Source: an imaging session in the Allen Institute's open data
# Somatostatin cells on a first day with new images: quiet, selective and slow to start

For an hour, 18 inhibitory neurons in a mouse's primary visual cortex answered flashed photographs with small, scattered responses. Then a film came on, and the typical cell reached twelve times its average response to its best photograph. Those last five minutes held 69% of all the calcium events detected in a 75-minute session.

The cells had therefore spent most of the task near the bottom of their range, and a good deal happened down there. The photographs were new to the mouse. Most of the fifteen cells that came to answer them were weak for the first four minutes. Their preferences among the pictures then kept shifting for the rest of the hour. When one picture replaced another, about half the cells responded less while two responded more, so that the average showed nothing.

## The circuit and the experiment

Somatostatin-expressing (Sst) interneurons are known to collect excitation from nearby pyramidal cells and to return inhibition, largely onto dendrites. Their excitatory inputs facilitate, growing stronger during a train of spikes, which makes their inhibition arrive late (Stachniak et al., 2023). They inhibit, and are inhibited by, a second class of interneuron, the VIP cells. In visual cortex, Sst cells favour strong stimuli and VIP cells weak ones (Millman et al., 2020). Only Sst cells were recorded here, so every statement about their partners is borrowed or inferred.

The mouse was a six-month-old male in the Allen Institute's Visual Behavior project. Its Sst cells carried the calcium indicator GCaMP6f and were imaged 31 times a second in one plane, 275 µm deep, probably in lower layer 2/3. A photograph appeared for 250 ms every 750 ms, repeating until it changed to another. Licking 150–750 ms after a change earned water. A few flashes were left out at random. The mouse had trained on other pictures, and this was its first session with these eight. Five minutes of grey screen came before and after the task, followed by ten passes of a 30-second film. The mouse was a keen runner, moving for 93% of the task.

Activity is given as the percentage rise of fluorescence above rest, and a flash response is the rise from just before the flash to 150–450 ms after onset. A bright background makes these percentages small, so ratios are the better guide. All measurements come from this one session.

## The film recruits the cells together

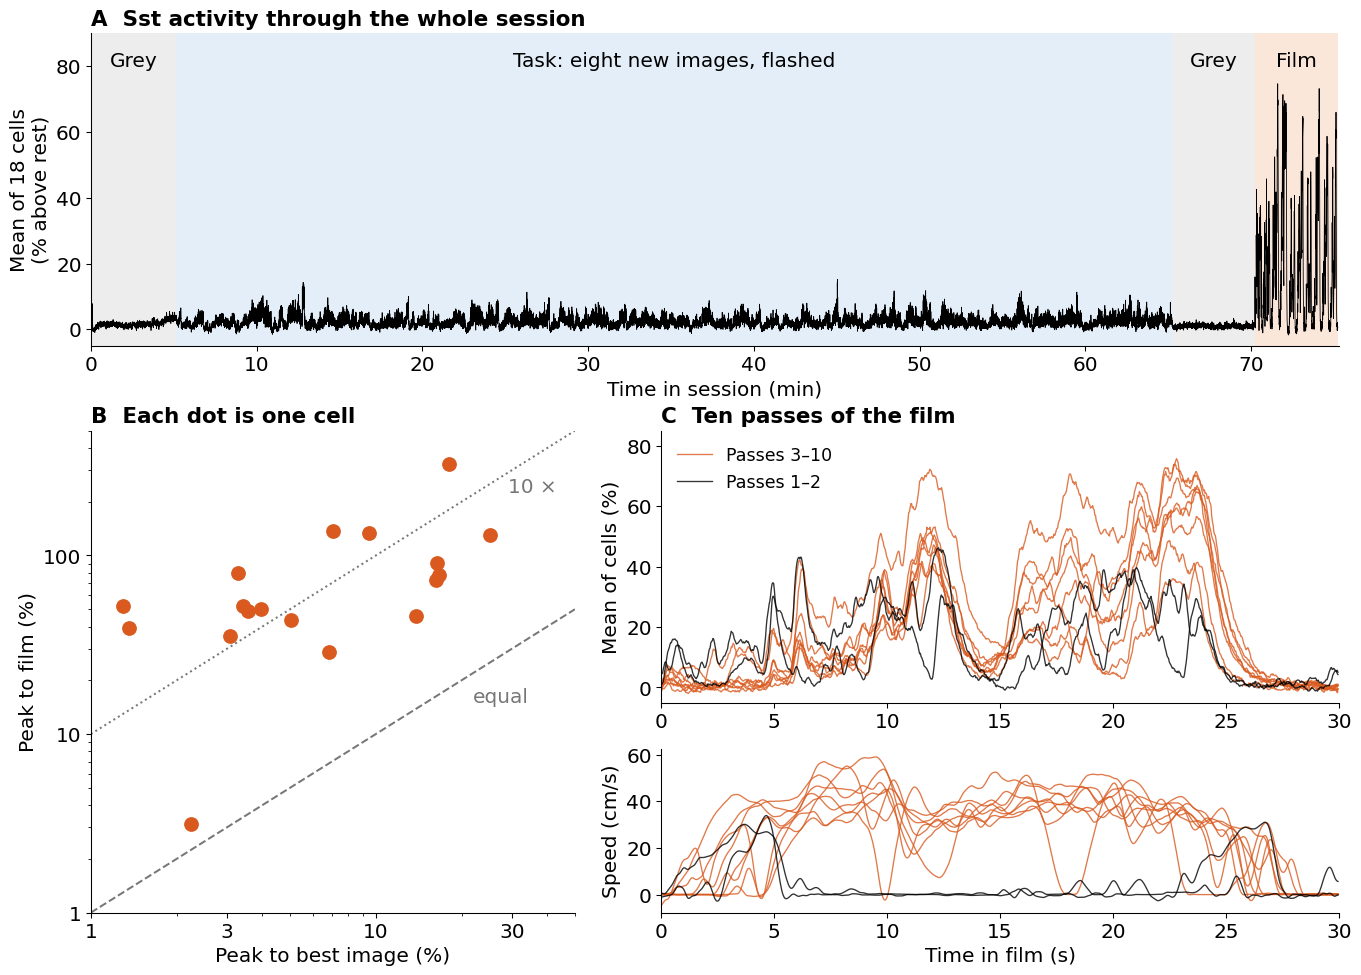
On the grey screen the cells' signals were almost flat. Fifteen of the 18 produced no detected event in ten minutes, although the mouse ran for 99% of that time. The median cell produced about one event a minute during the task and 34 a minute during the film, and film events were about twice as large. Its averaged response peaked at 52% for the film and 6% for the best photograph. Compared cell by cell, the median ratio was 12 (panel B). Single responses were closer: the largest in the film was typically 2.7 times the largest in the task.

Seventeen cells followed the film reliably, with a typical correlation of 0.70 between passes. Two of them had given no measurable response to any photograph. The cells also rose and fell together. At least half of them were clearly active at once for 41% of the film, which almost never happened during the task.

Arousal does not explain the contrast. In the last five minutes of the task the pupil was within 1% of its size during the film and the mouse ran faster, yet mean activity was 2.6% against 18.5%. Nor is it only that calcium accumulates during a longer stimulus: the steepest rise within 0.3 s was still seven times larger for the film.

The mouse's running also became locked to the film. On each of the last eight passes it halted between 25.5 and 28.2 s (panel C). Sst activity had already collapsed by about 25 s, as it did on the first two passes, when the mouse was mostly still. The film thus set the main timing of the response.

One possible mechanism is facilitation. Continuous moving scenes could keep pyramidal cells firing long enough to strengthen their synapses onto Sst cells, whereas a brief flash ends as that process begins. But the film also offered far more scenes, required no task, and had presumably been seen on earlier days. This session cannot rank those causes.

## Each photograph engages a few cells

Fifteen cells responded to the onset of the photographs, and the task results below concern them. They reached half their peak about 160 ms after onset and peaked near 290 ms, after the picture had gone. None responded to an omitted flash. Activity simply sank to its grey-screen level.

These cells were selective. The median cell gave more than half its best response to only two of the eight pictures, and different cells liked different pictures: their preferences correlated by just 0.06 on average. An average flash detectably activated two of the 18 cells, and 17% of flashes activated none. Even its best picture drew a detectable response from the median cell on only 30% of flashes, with a range across cells of 8% to 64%.

Strong responses came in streaks. For its best picture, a cell's departure from its usual response correlated by 0.37 with its departure on the next flash, and still by 0.21 ten flashes later, partly through the slow shifts described below. Little of this variation was shared between cells (0.06 overall, 0.12 for a picture that both liked). Despite it, the fifteen cells identified the picture on 61% of held-out single flashes, where chance is 12.5%.

Sst cells that all summed the same local activity would not behave like this. More likely, each draws on a partly different set of pyramidal cells, and weak drive lets only its strongest inputs show. Calcium imaging misses sparse spiking, so it probably exaggerates the selectivity.

## Responses are weak for the first four minutes

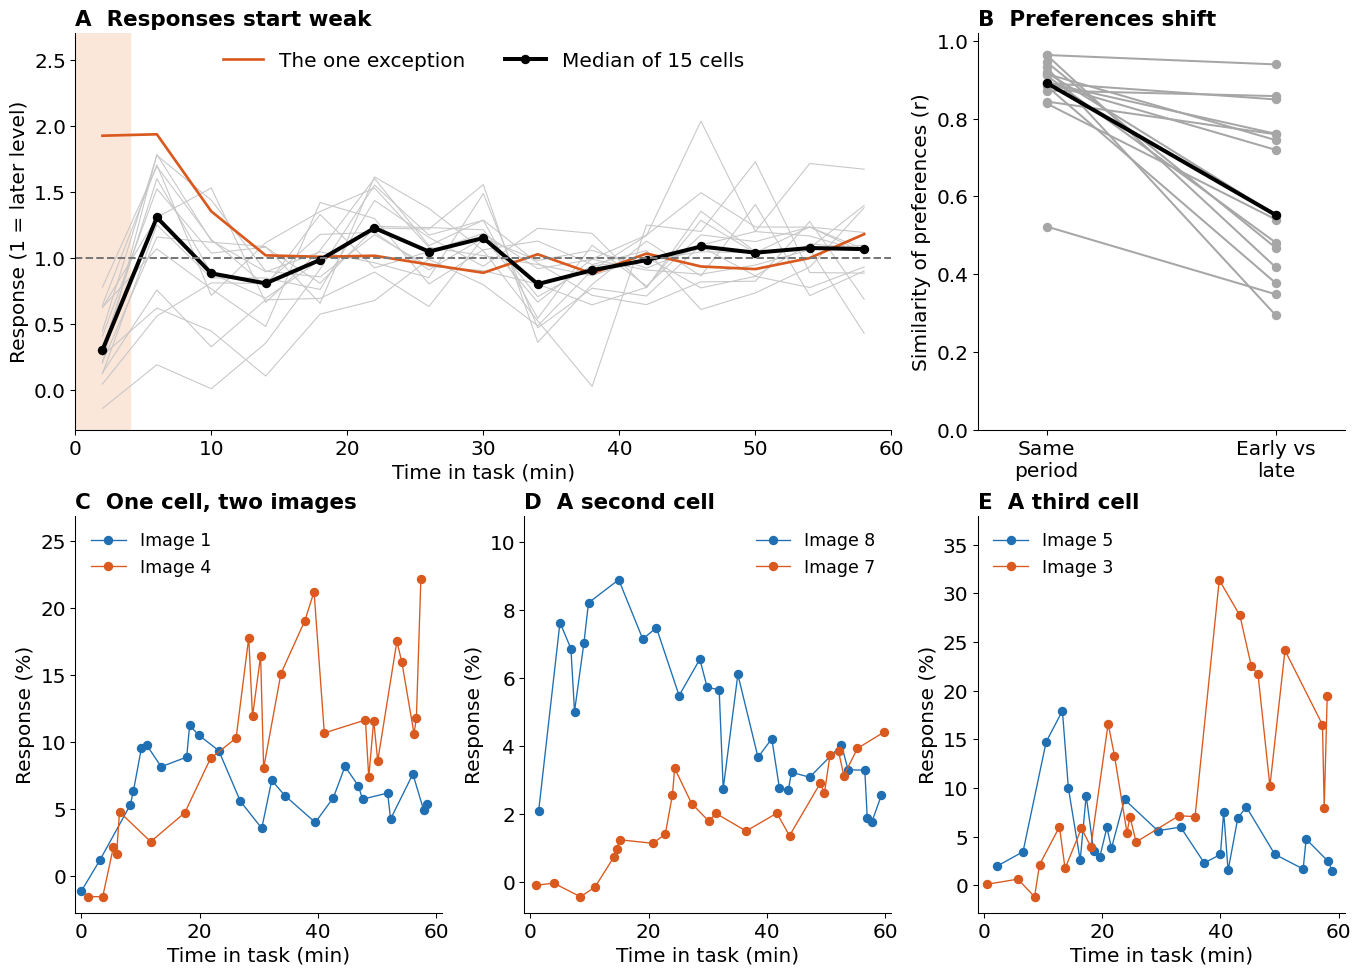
Many visual neurons respond most to a picture's first appearances. These cells did the reverse. During the first four minutes of the task, the median cell gave about a third of the response it later gave to the same pictures, and 14 of the 15 were below their later level. No other four-minute stretch came close: outside the mouse's long pauses, all lay between 0.8 and 1.3 times that level (panel A). The population identified the picture on 23% of flashes in those first minutes, on 54% over the next six, and on 65% thereafter.

Most cells had caught up by minutes four to eight, though a few took longer. One cell ran the opposite course, starting at twice its later response and settling within about a quarter of an hour.

The mouse itself was hesitant at first. It slowed from 20 cm/s on the grey screen to about 9 cm/s when the pictures began. That accounts for only part of the weakness. Among flashes seen at similar speeds, early responses were 0.44 of later ones, and about half with pupil size or gaze direction also matched. Ten of the cells also started dimmer at rest, probably because the focus drifted. Relative to each cell's own brightness, early responses were about 0.45 of later ones, and 12 cells still started low. The cells therefore probably began at nearer half strength than a third.

Other work supplies a candidate mechanism. In this task, new pictures drive VIP cells whereas familiar ones suppress them (Garrett et al., 2020). Sst cells in layer 4 respond more to a grating as it becomes familiar over days (Hayden et al., 2021). My guess is that novelty-driven VIP cells held these Sst cells down, and that part of this restraint lifted within minutes. No familiar pictures were shown for comparison, however, so the cells might start any session slowly.

## Preferences keep moving after strength has settled

Once the opening minutes had passed, the total response held steady. It averaged 2.5% in minutes 4–20 and 2.5% in the last twenty minutes. Underneath that constant total, cells exchanged one picture for another (panels C to E above, where each dot is one run of repeats).

One cell's response to one picture grew from 2.7% to 11.7%, while its response to its former favourite fell from 8.8% to 6.0%. A second cell lost more than half its response to one picture and gained nearly sixfold for another. A third gained sixfold for one picture and lost about 40% for another. These are among the clearest cases, but the tendency was general. Preferences measured on separate flashes from the same period correlated by 0.89 in the median cell, against 0.55 between the early and late periods. All 15 cells agreed less across periods than within them (panel B).

The drifting focus would scale a cell's responses together, and could not easily move them in opposite directions. The eye is a more serious rival. Gaze crept sideways over the hour, although the three exchanges survived when horizontal gaze was matched. The pupil also widened by 17%, so steadily that its effect cannot be separated from elapsed time. Nine cells showed a significant change of preference taken alone, four after allowing for gaze and speed, and one after allowing for the pupil too.

The preferences did move, but the cause is open. Responses to natural films are known to drift over weeks in this cortex (Marks and Goard, 2021). Here Sst cells may be inheriting a much faster rearrangement among pyramidal cells as the pictures become known. Rising arousal or the shifting eye could equally be changing which inputs dominate.

## A change of picture splits the population

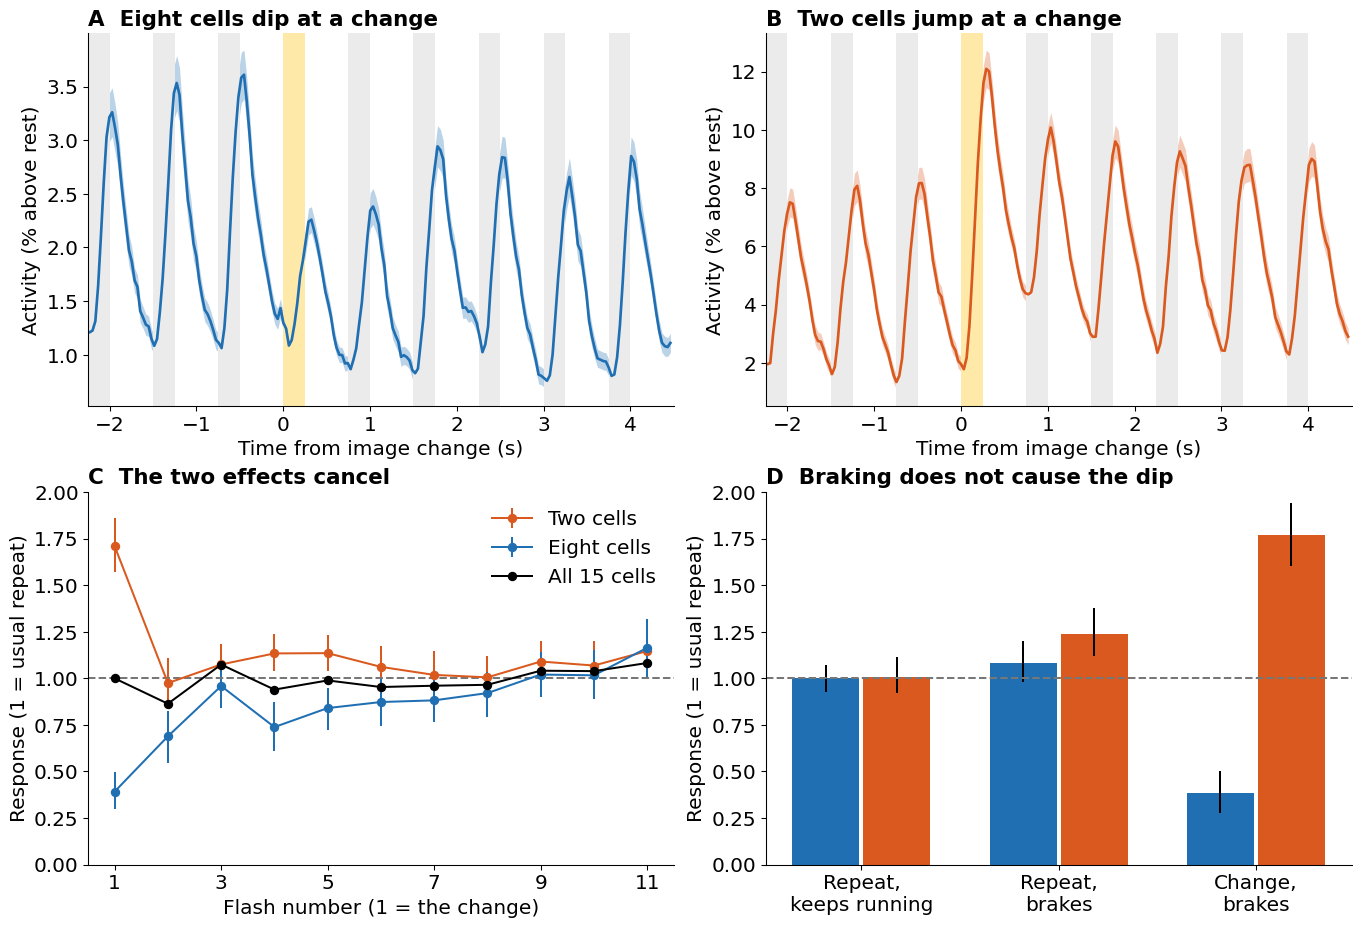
Summed over the fifteen cells, the response to a changed picture was 1.00 times the response to that same picture as a repeat. This concealed two opposite behaviours. Eight cells gave only 0.39 of their usual response at the change. They recovered most of it within two more flashes and the remainder over about six seconds. Two cells gave 1.71 times their usual response and were back to normal on the next flash. The other five showed no clear difference. The stronger of the two enhanced cells was also the lone cell that had started the session strong, so it may favour newness over both seconds and minutes.

The division held up on fresh trials. Cells sorted on half of the changes gave about 0.44 and 1.5 times their usual responses on the other half. The exact balance is less secure. Other ways of measuring put the dip between about 0.4 and 0.7. The enhanced pair were also among the brightest cells and weigh heavily in the sum; the median cell gave 0.6. Counted as large, discrete events, the total was about 60% above an average repeat, but little different from the flash just before the change.

The mouse braked at most changes, which shifts the brain slightly and could mimic a dip. But it also braked at 364 repeats, with a similar shift, and there the eight cells responded normally, at 1.08 (panel D; error bars are 95% intervals). Only one of them was clearly dimmed by braking alone. Braking may explain part of the enhancement, since the two enhanced cells reached 1.24 on those repeats.

A mere break in the rhythm produced neither effect. After an omitted flash, the eight cells gave 0.94 of their usual response and the enhanced pair 0.99, allowing for the fading calcium signal on which an ordinary repeat rides. Whatever builds up in the eight, or wears down in the pair, thus seems tied to one particular picture and survives a gap of more than a second.

Both weakening and strengthening during stimulation have been described among Sst cells (Heintz et al., 2022). The dip could reflect fresh inputs that have not yet facilitated, or a burst of VIP inhibition at the change. Either would briefly relieve some dendrites of inhibition just as new information arrives.

## Responses weaken when the mouse stops

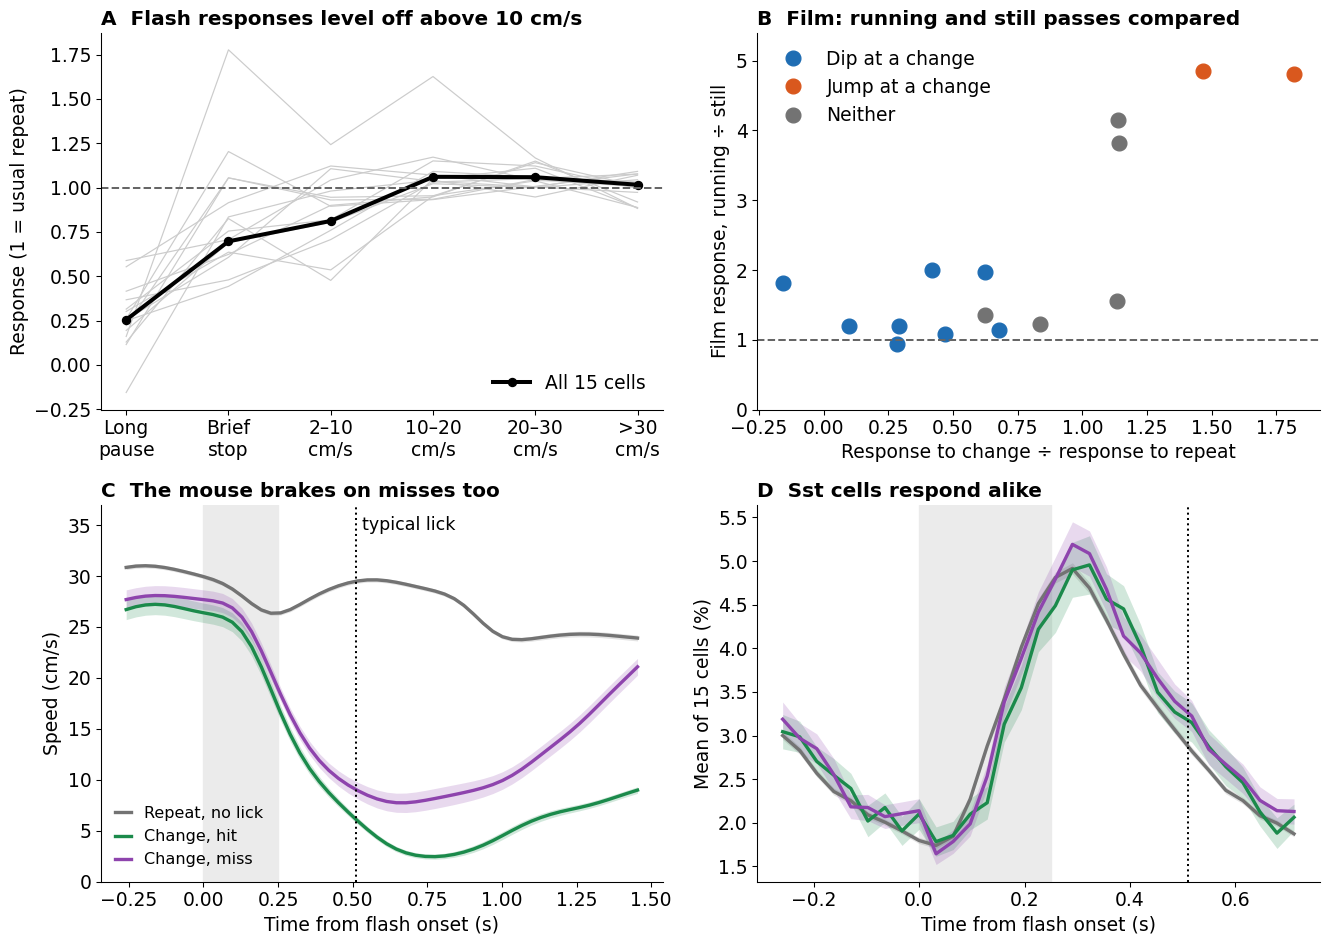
Speed made little difference to flash responses from 10 cm/s to beyond 30 cm/s (panel A). Responses fell to about 0.8 of their usual size at a slow walk and 0.71 during brief stops, both often accompanied by licking. In the three long pauses after the opening minutes, each lasting 30–60 s, they fell to 0.23, and every cell was reduced.

Those pauses were not quiet rest. The pupil shrank, the lick sensor was touched about twice a second, and the eye could not be tracked half the time, which suggests grooming. Responses were at least as weak when the eye was visible, so a covered eye is not the whole explanation.

The film drove the cells strongly even without running. Over the stretch where the mouse stood still on the first two passes, the median cell's response was 1.6 times as large on the eight running ones. Four cells gained about four- to fivefold, while the other thirteen at most doubled. Those four included both cells enhanced by a change and none that dipped (panel B; rank correlation 0.62 across cells). This hints at two kinds of Sst cell, but only weakly. The still passes came first, the second showed similar signs of grooming, and the change-preferring cells were not especially sensitive to pauses during the task.

Running is known to raise Sst responses to visual stimuli (Pakan et al., 2016), probably by amplifying the excitation that reaches them. It can also raise their activity on a grey screen (Dipoppa et al., 2018). Here it brought almost no events on grey, but the mouse stood still there for only seconds, so steady firing during running would have passed for rest.

## Before the lick, the legs tell more than the Sst cells

By its licks the mouse performed poorly. It caught 74 of 196 changes (38%) and also licked at 13% of repeats. Its legs gave a different account (panel C above). When running, it at least halved its speed at 92% of changes, including 87% of those scored as misses, against 14% of repeats. Braking began about 0.2 s after onset, some 0.3 s before the typical lick. On 47 of the 122 misses, the first lick came within the 750 ms after the deadline. The mouse evidently saw most of the changes that it failed to report.

The Sst cells responded alike on hits and misses (panel D). The eight dipping cells gave 0.41 of their usual response on hits and 0.38 on misses. On a scale where 0.5 is chance and 1 is perfect, the population predicted the outcome at 0.51 before the flash and 0.50 during the response.

Ahead of mistaken licks at repeats, the cells did carry a weak signal, scoring 0.63. It appeared only as braking began. The displacement of the brain itself predicted those licks at 0.95, and nothing remained of the cells' signal once that was allowed for. It cannot be counted as a decision signal. Whether a noticed change became a timely lick may have been settled elsewhere, though a sample of fifteen cells could miss a weak influence.

## What the session suggests

In this mouse, Sst activity depended on which picture was shown, how long it had been repeating, how far the session had run and whether the animal was moving. My reading is that many of these cells supply inhibition for input that persists. They were weak when the pictures were brand new or had just changed, and strongest during a continuous film. A small minority favoured new input instead. Following the same cells through familiar pictures on another day would show how much of their slow start and shifting preference belongs to learning.

